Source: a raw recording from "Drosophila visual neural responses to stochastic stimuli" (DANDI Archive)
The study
The authors alter ion channel expression in single cell types of the fly's motion-detection circuit and ask how the timing of excitatory and inhibitory inputs relates to the speed tuning of motion detection. T4 (light edges) and T5 (dark edges) are direction-selective; T4 receives inhibition from Mi4 and the amacrine cell CT1.

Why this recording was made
It is one of many sessions across manipulated and control flies. This living female carries RNAi against the calcium channel cacophony in CT1. The imaged cells are T4 and T5, expressing GCaMP6f (brighter when calcium rises), by two-photon microscopy of the optic lobe (930 nm). Left: fluorescence at fixed contrast. Right: dF/F against each pixel's 25th percentile in this clip, from -35.5% (black) to +494.6% (white), dim pixels damped. The clip covers 0 to 59.69 s, the first 780 of 12762 raw frames, 4 averaged per frame (about 0.31 s each, taking 13 Hz as the rate). The session included isolated bars, but what was shown when is not stored. Stripes or uniform flicker are probably stray stimulus light. Frames appear already motion-corrected, so black margins and jumps can occur. Scale and orientation are unknown. The clip was not chosen for its content and may be uneventful.

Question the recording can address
Where and when does calcium change in T4 and T5 neurons during a visual stimulus session in this fly?

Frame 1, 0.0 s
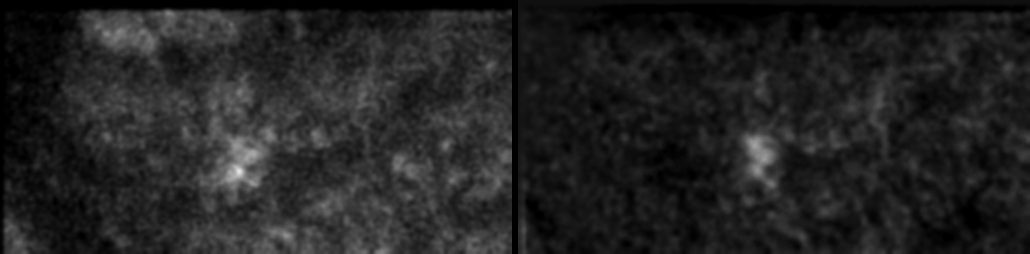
T4 and T5 neurons are the fly's first strongly direction-selective cells, each watching a small patch of visual space. T4 dendrites in the medulla compare light-edge signals from neighbouring points, while T5 dendrites in the lobula do this for dark edges; both send axons to the lobula plate, sorted into layers by preferred direction. Excitation and inhibition arriving at different places and times make a dendrite depolarise for one direction of motion, and the resulting calcium entry brightens GCaMP6f. CT1, a wide-field amacrine cell with terminals that work almost independently in each column, supplies part of the inhibition. Cacophony is the voltage-gated channel that triggers transmitter release, so knocking it down should weaken or reshape CT1's output, though this clip alone cannot show that without control flies.

At the start, one small group of T4/T5 processes is already active: a compact, lobed cluster stands well above its own baseline, with a few weaker spots and a thin process beside it. Most surrounding neuropil sits near baseline. The bright tissue near the top edge barely registers in dF/F, so it probably reflects strong expression or resting calcium. Such local activity would fit a small stimulus in a few receptive fields, but spontaneous activity is also possible.

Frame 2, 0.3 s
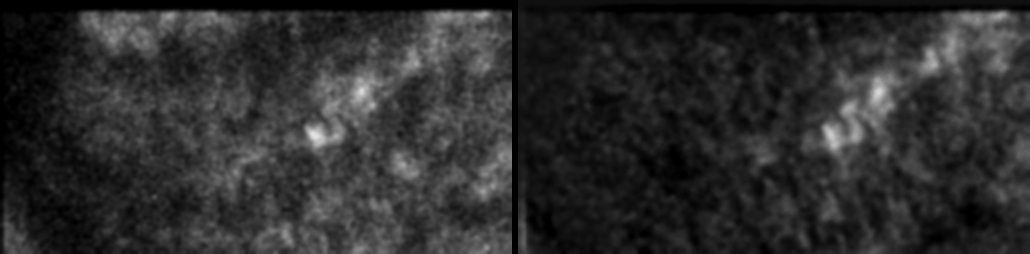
Calcium has fallen in the first T4/T5 cluster and risen in a row of neighbouring processes, so activity has passed to different cells within about a third of a second. The original cluster is nearly back at baseline, while a chain of discrete patches now runs obliquely from just beside it toward the far edge of the neuropil. Tissue movement is an unlikely cause, because other resting bright spots have kept their places.

Neighbouring columns view neighbouring points in space, so this handover would fit an edge or bar crossing their receptive fields, with each patch probably the dendrites or terminals of one or a few cells. The chain lit up within a single frame interval, so its order of activation cannot be read, and an elongated bar appearing at a new place would explain it equally well. The quick fall is plausible for GCaMP6f once calcium entry stops, and suggests the first cells' drive was brief.

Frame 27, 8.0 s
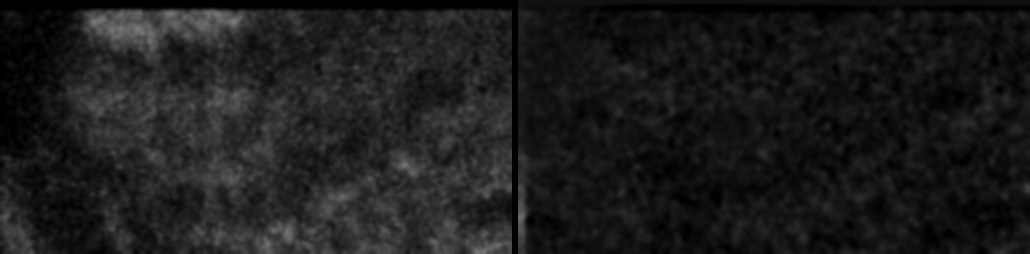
The T4/T5 cells finish passing activity outward and then fall silent. At 0.6 s the far end of the oblique chain is still gaining calcium while its inner part is already falling, so the handover continues in the same direction as before. By about 1.2 s the chain has lost most of its signal, and no group of processes rises above the background flicker up to 8.0 s. The resting bright tissue and the isolated bright spot stay in place, so the active processes probably did not simply drift out of focus.

The order along the chain favours an edge or bar moving across receptive fields over a long bar appearing everywhere at once. The cells' excitatory drive must have been brief, with calcium then pumped out or buffered, a speed GCaMP6f can follow. T4 and T5 respond mainly to changing light and little to a static scene, so this quiet probably marks a pause between stimuli. Several silent seconds also make frequent spontaneous firing a weaker explanation for the opening activity. With CT1's release probably reduced, these cells still show no sustained calcium elevation, but whether their resting level is normal needs control flies.

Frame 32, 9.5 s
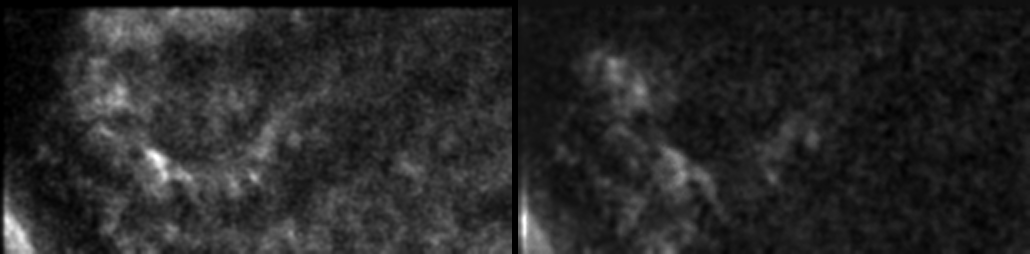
The T4/T5 cells are active again, and this time calcium builds over about a second and spreads to more processes, rather than passing on within one frame. A thin process brightens briefly at 8.3 s. By 8.9 s a broad patch beside it and a second patch further along the neuropil have risen together, and both keep gaining calcium as fine branches join them. The corner tissue brightens steadily with them, so it probably contains responding processes too. Only at 9.5 s does a separate arc of processes across the inactive centre stand clearly above baseline, while the first patches are still bright.

This staggered recruitment would fit a moving edge or bar reaching successive receptive fields, since neighbouring columns see neighbouring points. Other flies in this dataset, including genetic controls, also become active from about 8 s in their clips, so a shared stimulus programme is far more likely than spontaneous spread. The overlap could reflect continuing drive or slow clearance of calcium. The resting tissue near the top barely moves, arguing against movement as the cause. Whether reduced CT1 inhibition prolongs the responses cannot be judged without matched controls.

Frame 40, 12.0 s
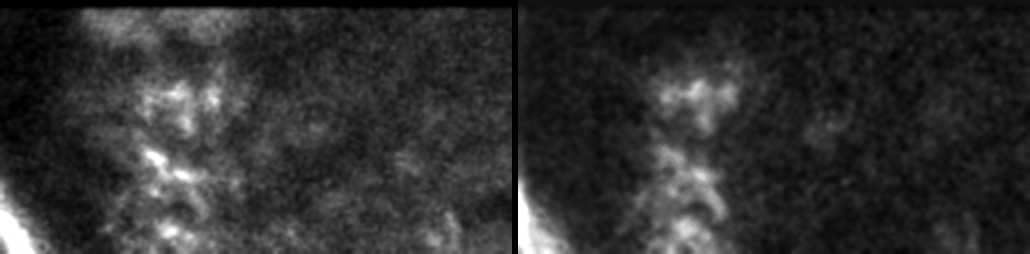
The T4/T5 cells finish one wave of activity and start a stronger one. Calcium leaves the first patches while the arc across the inactive centre strengthens at 9.8 s. By 10.5 s the arc's outer processes carry most of the signal, and by 11.1 s they hold only a weaker remnant. This handover supports the moving-stimulus reading.

The second wave begins faintly near the first broad patch at 11.1 s. By 11.7 s a compact cluster and two branched patches are strongly active together. At 12.0 s the cluster has dimmed and lobes further inward have lit up, the same general direction as before. Simultaneous activity in separated patches could reflect several retinotopic layers viewing the same point, though layers cannot be identified here. The larger response may mean a stimulus closer to these cells' preferred direction.

The corner tissue more than doubles its signal with the start of this wave, as it rose with the first. Movement of the brain is small by comparison, so this tissue probably holds T4/T5 processes driven by the same stimulus. Stray light would brighten the whole field, not one corner.

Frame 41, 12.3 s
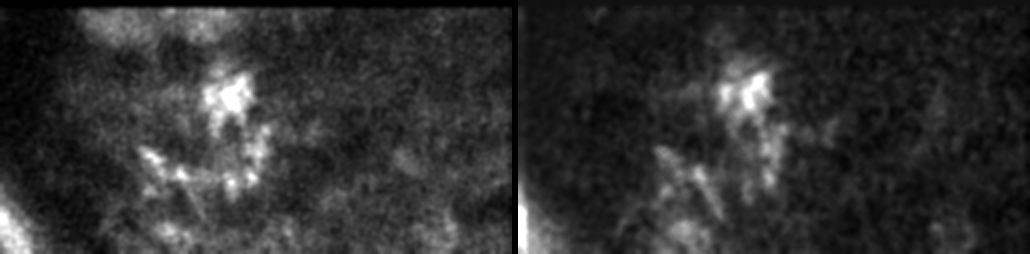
The second wave of T4/T5 activity moves on and intensifies, with calcium passing to cells further inward within a third of a second. The first two of the upper lobes have fallen almost to baseline, while a compact cluster starting at the innermost lobe now carries the strongest signal of this wave. A beaded arc of processes, quiet at 12.0 s, has lit up beneath it. The resting tissue near the top stays in place, so this is recruitment of new processes rather than a shift of the brain.

The lower patches and their thin process have dimmed but remain active, so calcium clears unevenly. Their drive may have lasted longer, or these compartments may clear calcium more slowly. Upper and lower activity both extend inward, which strengthens the idea that separate retinotopic maps are following one moving edge or bar. The cluster's strength may reflect better-driven cells or denser GCaMP6f-filled branches; CT1's contribution cannot be separated here.

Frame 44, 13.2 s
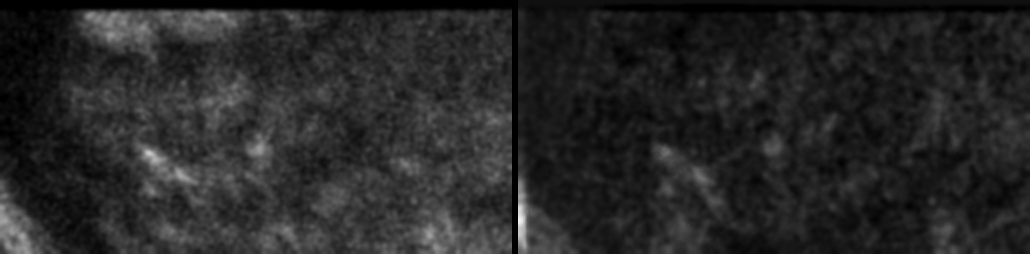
The second wave of T4/T5 activity makes one last handover and then collapses. At 12.6 s the compact upper cluster is already losing calcium, its earlier-lit side first, while the middle of the beaded arc strengthens and a separate spot further along lights up. By 12.9 s calcium has dropped steeply in the cluster and the arc, and no new processes take over. At 13.2 s only a faint arc spot and the weakly active lower branch and thin process remain.

The handover fits a moving edge or bar. Old and newly recruited processes then fade together, so the stimulus probably ended or left these cells' receptive fields, and GCaMP6f reports calcium clearing. The resting tissue near the top persists, making loss of focus an unlikely main cause, though slight movement could sharpen the drop. The lower branch's lingering signal supports uneven clearance or longer drive. The near-complete recovery shows that reduced CT1 output, if achieved, does not leave these cells persistently active.

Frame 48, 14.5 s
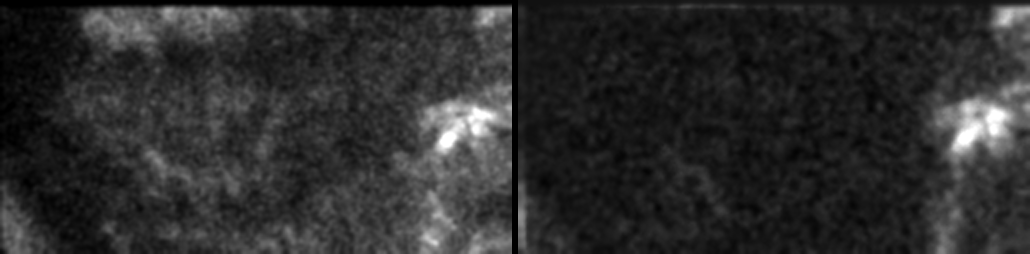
A new group of T4/T5 processes, across the silent neuropil from the fading lower branch, gains calcium strongly. A thin curved outline shows there at 13.5 s and becomes diffuse patches at 13.8 s. By 14.2 s these are a lobed cluster, and at 14.5 s its branches are brightest, with a process below and tissue at the far upper edge also raised. Meanwhile the earlier branch and the corner tissue keep losing calcium, continuing their slow clearance.

This build-up over about a second would fit a stimulus entering another set of receptive fields, with calcium accumulating as drive continues. No intervening processes light up, so a continuous sweep cannot be traced from the second wave; the same stimulus arriving further along its path and a new one are both possible. Another knockdown fly in this dataset lights a group on the same side of its field at the same clip time, which supports a stimulus-driven response.

A focus change is an unlikely cause. The resting tissue near the top and the fine texture of the silent neuropil stay the same, and the isolated resting spot becomes harder to pick out beside the bright cluster without losing brightness.

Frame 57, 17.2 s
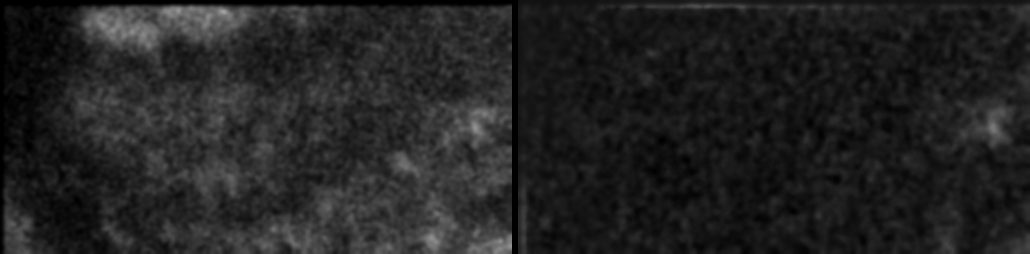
The T4/T5 cluster loses its calcium in place, with no handover to neighbouring processes. Its signal falls continuously from the 14.5 s peak, reaches half by about 15.7 s, and leaves one small patch at 17.2 s. The process below fades with it, and the raised tissue above fades steadily to about a quarter of its peak by 16.3 s.

This is slower than the second wave, where the compact upper cluster lost over two thirds of its signal in 0.6 s and the lower branch took about 0.7 s to fall by half. The decline is gradual and the silent neuropil keeps the same fine texture, so a return of the focal plane is not needed to explain it. Weak continuing drive, or slower calcium clearance in these processes after a strong response, fits better; the clip cannot separate the two. Different compartments of the same population evidently recover at different speeds. A slow decay in one cluster of one fly is not evidence that reduced CT1 inhibition prolongs responses.

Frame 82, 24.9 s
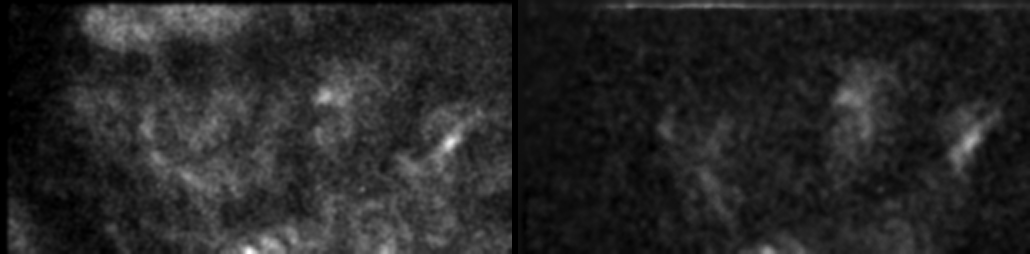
The T4/T5 cells go through a quiet period and then respond in several separate places together. The small leftover patch keeps a weak, slightly fluctuating signal to 19.7 s, is barely visible at 20.9 s, and has gone by 22.5 s. Such a long tail is slower than GCaMP6f clearance after brief drive, so weak continuing input or slow calcium removal in these processes probably contributed.

At 23.7 s two faint groups appear on opposite sides of the neuropil. By 24.6 s a lobed patch and an oblique process near the old leftover patch have jumped up on the far side, and at 24.9 s a cluster at the lower edge and a weaker, broken arc across the neuropil have joined them. The lobed patch and the arc both lie inward of the faint groups, which would fit a moving edge or bar represented in several retinotopic maps.

The corner tissue, which rose strongly with the first two waves, stays at rest this time. Background light in the dark margin also falls here, whereas it rose during those waves, probably because the stimulus screen is dimming. The corner may therefore hold processes that answer brightening only, as T4 dendrites would, but this is a guess.

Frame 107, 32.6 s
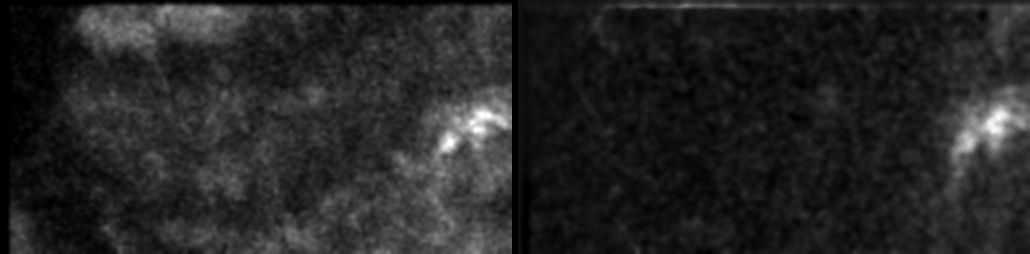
The T4/T5 cells complete the third wave, fall silent, then produce a strong local response. By 26.2 s the oblique process has lost its calcium and the lobed patch and arc are fading, while the lower-edge cluster stays strong. From about 26.8 s a compact patch on the arc and a process nearer the lower margin light up as that cluster declines. These outlast the cluster, but only a trace of the arc patch remains at 30.2 s, and all are near baseline at 31.4 s.

This staggered recruitment would fit a stimulus crossing successive receptive fields, though the active patches are too scattered to trace one continuous path. The arc patch's lingering signal probably reflects longer drive or slower clearance.

A lobed cluster with a trailing process appears faintly at 32.3 s and is strongly active by 32.6 s, while the other groups stay largely quiet. It occupies almost exactly the processes that responded at 14.2–14.8 s, so the same cells are being driven again, probably by a new stimulus entering their receptive fields. The fine texture of the silent neuropil matches the earlier quiet periods, making a focus shift an unlikely cause.

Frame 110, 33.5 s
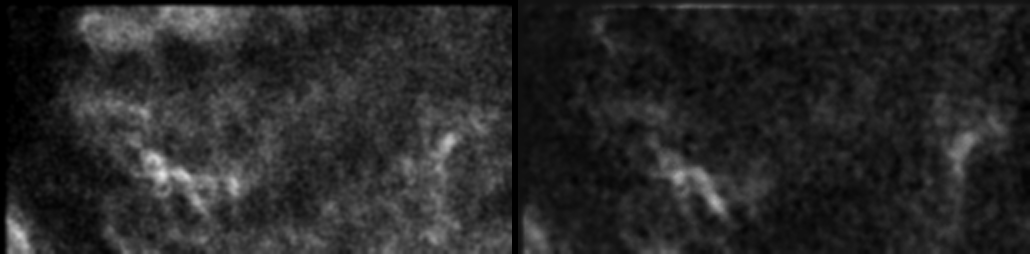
The T4/T5 cells pass calcium along within the lobed cluster, and a second set of processes then appears across the neuropil as the cluster fades. At 32.9 s the peak has moved from the outer lobe to the inner one, next to the trailing process. By 33.2 s that inner lobe and process hold most of the signal, and by 33.5 s both have dropped sharply. This inward handover fits a stimulus crossing neighbouring receptive fields and makes a single spontaneously active cell less likely.

The opposite processes emerge at 33.2 s as a thin branching chain, with a weaker band above, and strengthen at 33.5 s. They could belong to another retinotopic map or to cells viewing a later stimulus position. The nearby corner tissue rises with them, as it did in the first two waves, and background light is again increasing, so a joint response to a brightening stimulus is the simplest reading. The field shifts slightly, but the resting tissue near the top stays put and the cluster declines in place.

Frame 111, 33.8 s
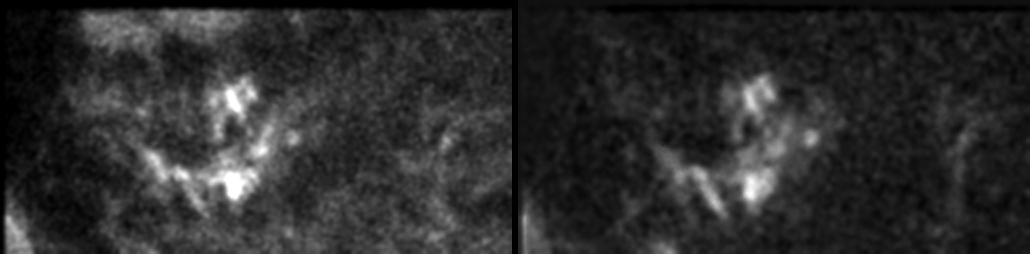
The T4/T5 cells widen the response sharply: within one frame interval calcium jumps in processes just inward of the thin branching chain. A compact lobed cluster, a stronger one below it, several weaker patches between them and a separate round spot, perhaps a process cut in cross-section, were all near baseline at 33.5 s. The chain's outer part has dimmed while its oblique branch stays active, and the lobed cluster across the neuropil is almost silent.

This inward recruitment again fits a moving edge or bar reaching neighbouring receptive fields. The upper and lower clusters, lit together, could be separate retinotopic maps viewing one position, though their order is hidden within the frame. The field shifts slightly, but the resting tissue near the top barely changes, so real calcium entry is the better explanation. A genetic control fly in this dataset responds about as strongly at the same clip time, so the size of this response alone is no sign of weakened CT1 inhibition.

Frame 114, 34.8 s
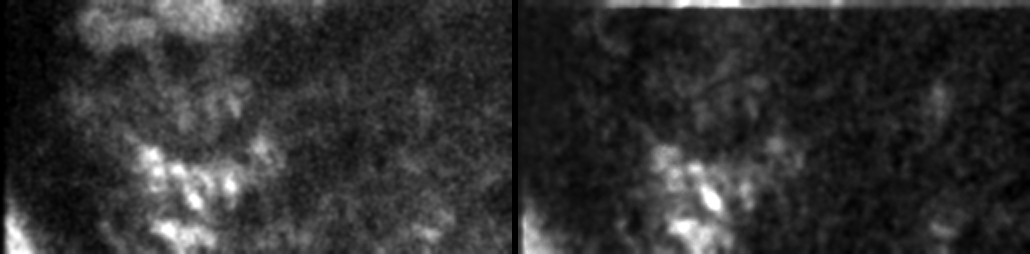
The T4/T5 response peaks and then turns back toward the near side. At 34.2 s calcium climbs further in the upper and lower clusters, and a strong patch and the round spot between them join in, so drive was still building in the cells recruited at 33.8 s. By 34.5 s the upper cluster has weakened and the round spot has gone, while the lower cluster and inner patch stay active, which fits drive ending at different times in different cells.

At 34.8 s both clusters have lost most of their signal, the oblique branch has become a bright, compact segment, and a lobed group glows at the lower margin. That group was already faintly raised at 34.5 s. The newly active processes lie outward of those that were active at 34.2 s, so activity has begun to move the opposite way from the inward recruitment just before.

The brain does jolt at this moment and probably exaggerates some changes, but the residual shift is several times smaller than the distance the activity covers. Other flies, including genetic controls, also reverse the direction of their activity at this clip time, so a stimulus reversing or crossing from the other side is more likely than a focus change.

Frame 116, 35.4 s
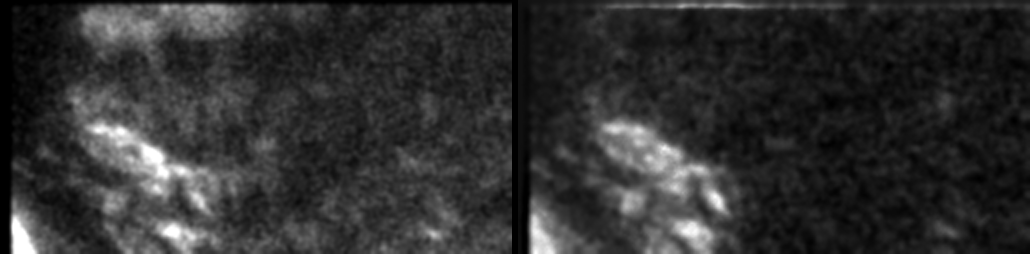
The T4/T5 cells carry the wave outward, the reverse of the earlier inward sweeps. At 35.1 s an elongated band lights up outward from the oblique branch's compact segment, with a separate patch below, while the weaker inner spots beside that segment fade. By 35.4 s the band's outer part has strengthened and its inner part has weakened, so the peak is still travelling outward. Bright edges around a dimmer interior suggest a neuropil layer packed with GCaMP6f-filled branches. The compact segment and lower-margin group stay in place and dim only slightly.

An edge or bar crossing the same receptive fields in the opposite direction would explain this. Subtypes of T4 and T5 tuned to opposite directions send axons to different lobula plate layers (PMC7069908), so the band may belong to another subtype than the processes lit on the inward pass, but layers cannot be identified here. The corner tissue remains high, as in earlier waves. The field shifts slightly, yet activity in other flies, including genetic controls, travels the same way at this clip time, which a focus change in this fly would not produce. Nothing here isolates a CT1 effect.

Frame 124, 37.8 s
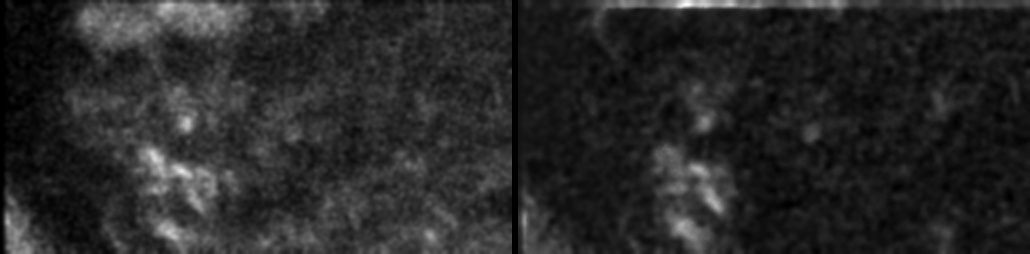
The T4/T5 cells complete the outward sweep while a smaller inner set stays raised for over two seconds. By 35.7 s the outer band has lost most of its calcium and a thin curved process has lit up beyond it; by 36.3 s both are near baseline. Each step lies further outward than the last, as expected if a moving edge or bar leaves the field on this side.

The band's inner end, the compact segment and the lower-margin group dim much more slowly, in place; the lower-margin group takes about two seconds to fall by half. The corner tissue declines at a similar pace, which looks like calcium clearing and not like the brain moving. Clearance after one brief drive should be faster, so input to these processes probably continued, or they remove calcium slowly. A faint patch above them strengthens gradually and forms a small bright spot by 37.8 s, possibly newly driven processes. Prolonged signal here is not evidence of reduced CT1 inhibition.

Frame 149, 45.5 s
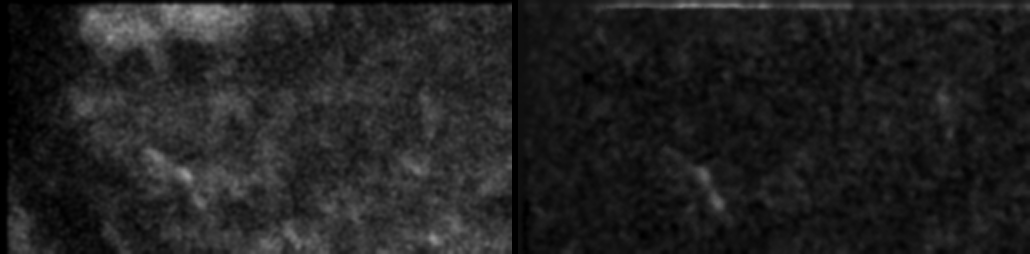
The T4/T5 cells drift back toward rest over nearly eight seconds, with no new wave and no handover to neighbours. The small bright spot that built up by 37.8 s has faded by 39.1 s, so any drive there was brief. The lower-margin group and the corner tissue fade by about 40.3 s and the band's inner end declines more gradually, while the compact oblique segment stays bright until about 43 s, then dims to two faint spots at 45.5 s.

This segment has been raised for roughly ten seconds, far longer than GCaMP6f needs to report clearance after brief calcium entry. Focus drift is an unlikely cause: from 39.5 to 45 s the fine texture of the silent neuropil matches that of earlier quiet periods, when this segment was dark. Weak continuing input or unusually slow clearance in one cell's process fits better. Background light stays raised over the same seconds, so a lasting bright stimulus may be what sustains the input, but that is a guess. Reduced CT1 inhibition could also prolong drive; one segment in one fly cannot test it.

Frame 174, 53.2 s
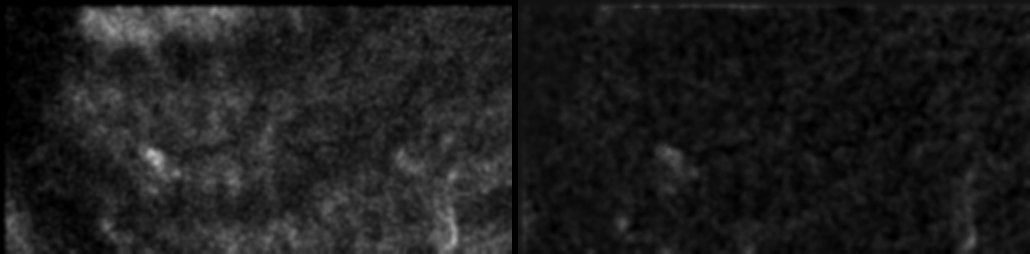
The T4/T5 cells break their long rest with a fourth wave, one of the broadest so far. At 46.5 s calcium rises in the inner arc and in a narrow process across the neuropil. On the near side the activity then moves outward step by step: to the old oblique segment by 47.1 s, to fine outer branches by 47.7 s, and to a thin outermost process at 48.0 s. On the other side the narrow process peaks at 46.8 s, patches just inward of it follow, and a cluster at the lower margin peaks at 47.7 s. This ordered sweep runs the same way as the one at 34.5–35.7 s. Other flies, including a genetic control, show it at the same clip time, so a shared moving stimulus is the likely cause.

A weaker second phase follows. The inward patches brighten again from 48.9 s and hand over to a process nearer the far edge at 49.8 s, while a faint outer group appears on the near side; both are gone by 50.8 s. The corner tissue stays nearly silent throughout, as at 24.9 s, and background light is falling again. An upright process stays raised for about five seconds, thinning by 53.2 s, and a weak patch persists near the oblique segment, suggesting continued weak input or slow clearance.

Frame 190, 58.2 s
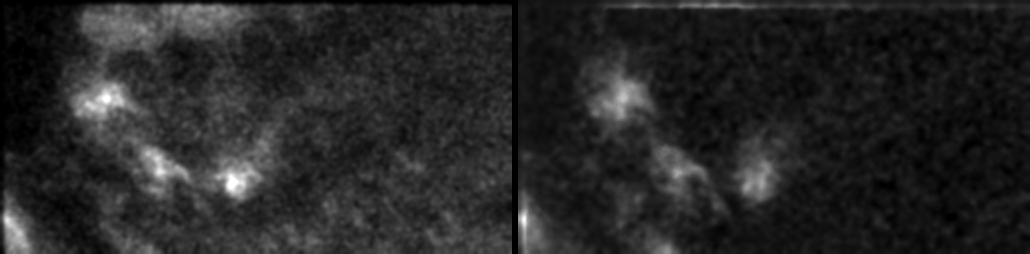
The T4/T5 cells finish their slow return to rest, then start a strong new wave confined to one side of the neuropil. The upright process is nearly gone by 54.8 s, and the weak signal near the oblique segment fades to almost nothing by 56.6 s. From about 56.9 s two groups rise faintly together, an outer one and one overlapping the old oblique segment. A compact cluster further inward appears at 57.5 s, still weak at 57.8 s while the outer group is already strong. By 58.2 s all three are strongly active, and the second has a trailing process.

Growth in place over about a second suggests sustained drive. The inward cluster's later rise fits a moving edge or bar entering from the outer side, with the separated groups perhaps belonging to different retinotopic maps. The opposite side stays silent, so recruitment is local. The corner tissue rises with the wave and background light increases, as in the first two waves and at 33.5 s but not in the third or fourth. This repeated pairing makes the corner more likely to hold processes driven by brightening than to be brightened by movement.

